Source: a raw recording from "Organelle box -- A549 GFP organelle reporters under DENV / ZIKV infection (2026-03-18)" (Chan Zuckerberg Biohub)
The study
Live A549 human lung adenocarcinoma cells, each well carrying one GFP-tagged organelle marker, are filmed by spinning-disk confocal under dengue virus infection, Zika virus infection, or no infection (two wells). For this marker there are 9 dengue, 9 Zika and 18 uninfected fields.

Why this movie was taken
It is one field of dengue well C6, in a collection made to compare organelle reporters across conditions over time; it was not chosen for what it shows. Left: GFP-tagged RAB11A, a marker for recycling endosomes, as the archive's maximum projection, which may not span the cells' whole depth. Right: one plane of label-free phase, reconstructed from brightfield. There are 4 frames, at 0, 6, 12 and 18 h after the first; filming began a few hours after virus was added, dose not given. Scale 0.353 µm per pixel. Fluorescence is reduced in size, with fixed contrast and gamma 0.7; the brightest parts can saturate. Bleaching, drift and focus are uncorrected. No channel reports which cells are infected, and cells can move, divide or detach unseen between frames. Fields of one well may overlap and are not independent replicates.

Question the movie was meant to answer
Do the distribution and brightness of the RAB11A reporter, or cell shape and number, change over 18 h in a dengue-infected well, and does any change differ from uninfected wells?

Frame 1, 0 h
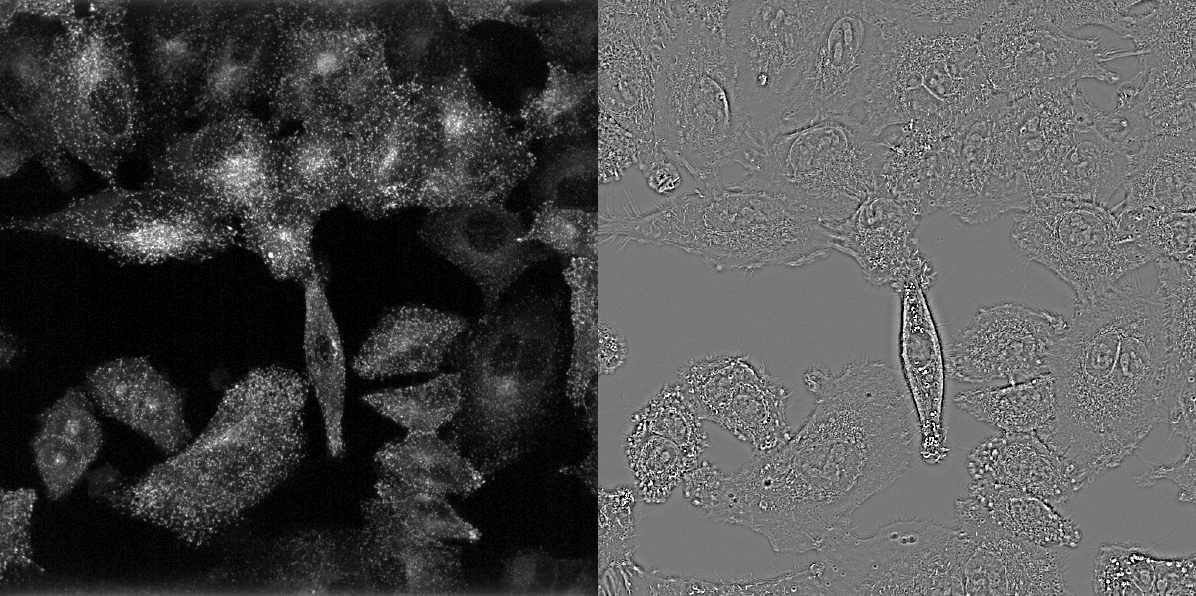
RAB11A is a small GTPase that, when GTP-loaded, sits on recycling endosomes and recruits motors and tethers that return internalised receptors and membrane to the cell surface. In many cells these carriers gather near the centrosome along microtubules, with other vesicles moving toward the periphery. Dengue replicates on remodelled ER membranes and leaves through the secretory pathway. The experiment therefore asks whether infection, directly or through stress, redistributes this recycling system or alters cell shape and survival.

A few hours after virus addition, the recycling compartment looks well organised but differs between cells. The spindle-shaped cell bordering the large gap packs RAB11A vesicles into a dense juxtanuclear cloud with puncta scattered outward, whereas the broad cell below the gap spreads them almost evenly to its edge. Two compact bodies beside that broad cell each hold two small foci, probably pericentrosomal, over a diffuse haze that may be cytosolic reporter. Two nuclear outlines can be made out in each, so they may be binucleate cells or closely apposed sisters. Brightness also varies between cells, plausibly through unequal expression or cell thickness.

Most cells are spread and attached, with visible nuclei, forming a patchy sheet with open spaces; one is narrow and strongly refractile. Infected cells cannot be identified, so this diversity is the starting point for comparison, not evidence of a viral effect.

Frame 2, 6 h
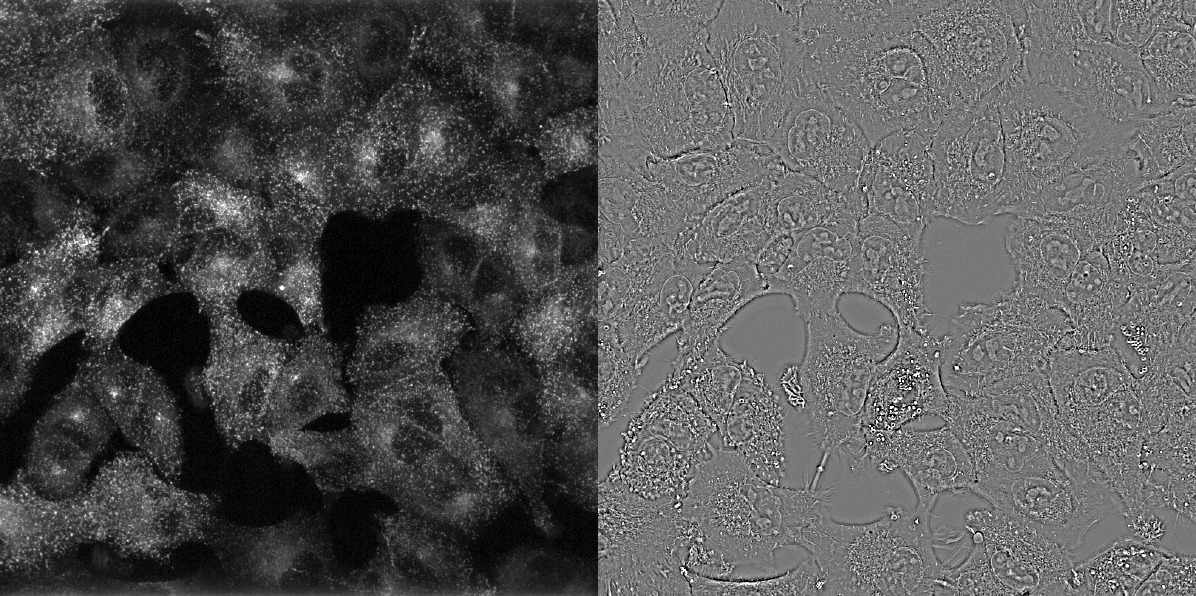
The cells have spread and moved into the open space, so a patchy sheet is now nearly confluent, with several separate gaps left, the largest 30 to 40 µm across. Open substrate has fallen from very roughly a quarter of the field to less than a tenth. Smooth, inward-curving margins around several gaps suggest contractile actin bundles under tension; in other epithelia, concave gap edges advance by such actin cables (PMC10482382). More nuclei can be made out than at 0 h, so arriving or dividing cells probably contributed along with spreading; six-hour sampling cannot separate them.

RAB11A carriers have been rearranged along with the cells but not lost: most cells still have scattered puncta, many with a juxtanuclear cloud. The two compact bodies at the lower left have enlarged and kept their haze, paired foci and two nuclei each, so they still look like binucleate cells or unseparated sisters.

The narrow refractile cell is no longer seen as such. A granular cell close to where it stood has a similar even RAB11A haze with a short bright focus beside the nucleus, so it may be the same cell after spreading, though detachment or migration is also possible. Granular cells and fragments could reflect stress or death, but the sheet as a whole is expanding. This gives no clear sign of dengue-induced damage, and uninfected fields are needed for comparison.

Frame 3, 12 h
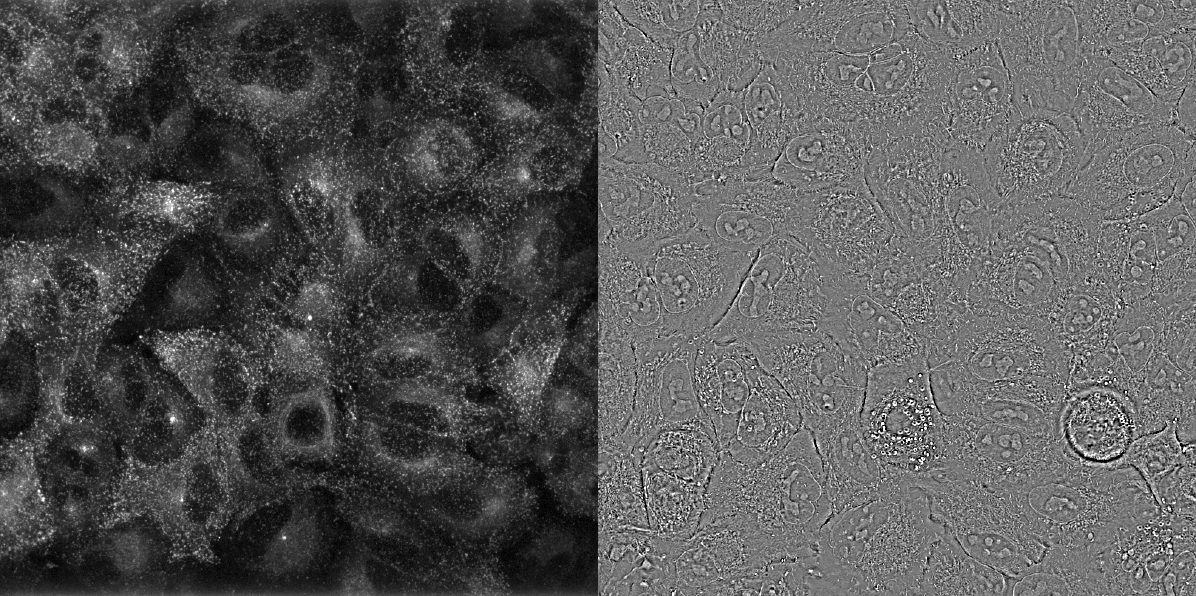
The cells have closed the sheet: the gaps of 6 h are now occupied, and phase shows nuclei and cytoplasm almost everywhere. Even the darkest remaining RAB11A area contains a nucleated cell, so it marks weak reporter expression rather than bare substrate. Visible nuclei have risen from roughly 45 to roughly 60 in the same field, so the cells are also becoming more crowded, through division, immigration or both, rather than only spreading.

RAB11A carriers remain punctate, and the densest juxtanuclear clouds are somewhat fewer and dimmer. The reporter as a whole has not dimmed: average signal over the cell-covered area is about the same as at 6 h, so the signal is more evenly distributed rather than lost. Dispersal of the compartment, arrival of cells with lower reporter levels, or focus could each account for this. Of the paired compact bodies, each still contains two nuclei and at least two foci, consistent with sister or binucleate cells.

A granular cell, probably the one seen beside the small gap at 6 h, has replaced its RAB11A focus with a hazy perinuclear ring, suggesting organelle reorganisation or stress. Another cell has rounded up, either for mitosis or through detachment or death. Neither can be attributed to dengue.

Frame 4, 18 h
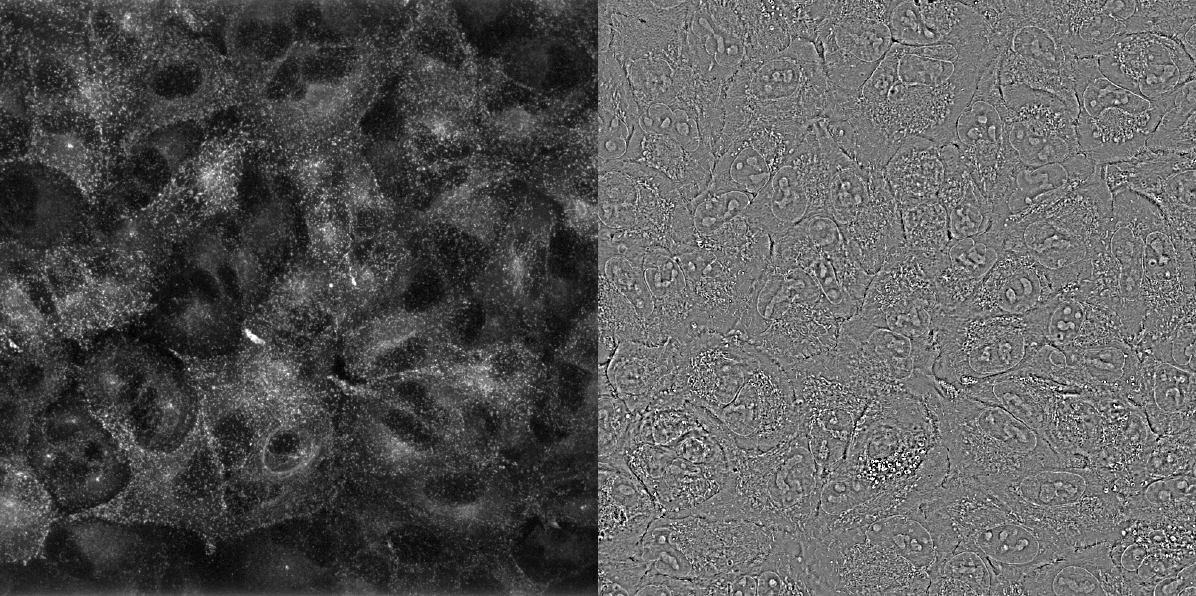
The sheet has stayed confluent while a few very bright RAB11A-reporter rods or streaks have appeared, some near apparent cell borders. The largest is about 8 µm long and two others are about 3 to 4 µm; none of these three had a clear counterpart at 12 h. A fainter streak runs beside a narrow slit, and there the change is less abrupt, since a narrow dark slit with thin streaks already lay there at 12 h. In other epithelia RAB11 endosomes are delivered to the midbody region and to nascent lumens (PMC4976216), so the rods could be such sites; membrane folds or reporter aggregates are alternatives. No marker here distinguishes them.

Elsewhere the carriers remain punctate, some with juxtanuclear clouds, and overall signal is similar to 12 h. The granular cell is still attached, with its perinuclear ring now thinner and sharper and its granules crowded to one side, which argues against rapid death. The paired bodies look rounder, with fainter foci; the lower one now shows three foci rather than two, so the simple two-centre picture is less secure. The rounded cell is gone: it divided and respread, moved or detached.

No widespread cell loss or common RAB11A redistribution appears by 18 h; only comparison with uninfected wells could assign subtler changes to dengue.

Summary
RAB11A marks recycling endosomes, which return internalised membrane and receptors to the cell surface. In other cells, motors on microtubules balance a pool near the centrosome against peripheral carriers. At 0 h this A549 sheet was patchy: some cells held a dense juxtanuclear RAB11A cloud, while others spread their puncta to the edge. By 6 h cells had moved and spread into most of the open space, leaving a few smooth-edged gaps, and most still held scattered carriers. By 12 h the sheet had closed and the densest clouds were somewhat fewer and dimmer, but average signal over the cells was about unchanged, so the reporter became more even rather than weaker. At 18 h the sheet remained confluent, most carriers remained punctate and overall signal was similar, while a few very bright rods had appeared. Visible nuclei roughly doubled, from about 30 (a likely undercount at 0 h) to more than 60, through division, immigration or both, so cells ended more crowded; general flattening is therefore a doubtful explanation for the weaker clouds.

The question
The movie answers this partly. Cell shape and cover changed clearly: an open sheet at 0 h was nearly closed at 6 h and confluent at 12 and 18 h. Cell number appears to have risen, without widespread loss. RAB11A changed modestly, with fewer very dense clouds by 12 h and local bright rods at 18 h; puncta persisted throughout.

Most of this also happens without virus. In three uninfected fields from two wells, cells likewise filled their gaps, puncta persisted, and the brightest cloud signal fell by 25 to 32% over 18 h, against 15 to 21% in this and two other dengue fields. Mean signal per covered area fell 6 to 19% in the uninfected fields, but ranged from an 8% fall to a 25% rise in the dengue fields, depending partly on how cell edges are drawn. That is a lead, not a dengue effect: there is only one dengue well, starting density and expression differ, and bleaching and focus are uncorrected. Infected cells are unmarked, so an absence of obvious damage does not show an absence of infection.

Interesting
1. Bright RAB11A rods, the largest about 8 µm long, appear at 18 h; a fainter streak borders a narrow slit already present at 12 h. They could be carriers supplying a new lumen, junction or cytokinetic bridge, or else membrane folds or aggregates. Bright streaks also occur at cell edges in two other dengue fields and, at 0 h, in an uninfected one, so they cannot be called dengue-specific. Minute-scale z-stacks, with staining for ZO-1, podocalyxin and midbody tubulin in infected and control wells, would identify them.

2. Two neighbouring compact bodies, probably the same from 0 to 18 h, each contain two nuclei and two RAB11A foci from the start; by 18 h the lower one shows three foci. They may be binucleate cells with two centrosomes after failed cytokinesis, or unseparated sisters. Cells with several nuclei are also seen in uninfected fields, so this needs no virus. Membrane, DNA and γ-tubulin labels would test it.

3. One granular cell, probably followed from 6 h and possibly the narrow refractile cell of 0 h, has a perinuclear RAB11A ring, hazy at 12 h and sharper at 18 h, and stays attached. This could be stress, vacuolation or infection; the link is speculative, and granular cells also occur without virus. Staining for dengue NS3 or dsRNA, lysosomes and lipid droplets could distinguish these.

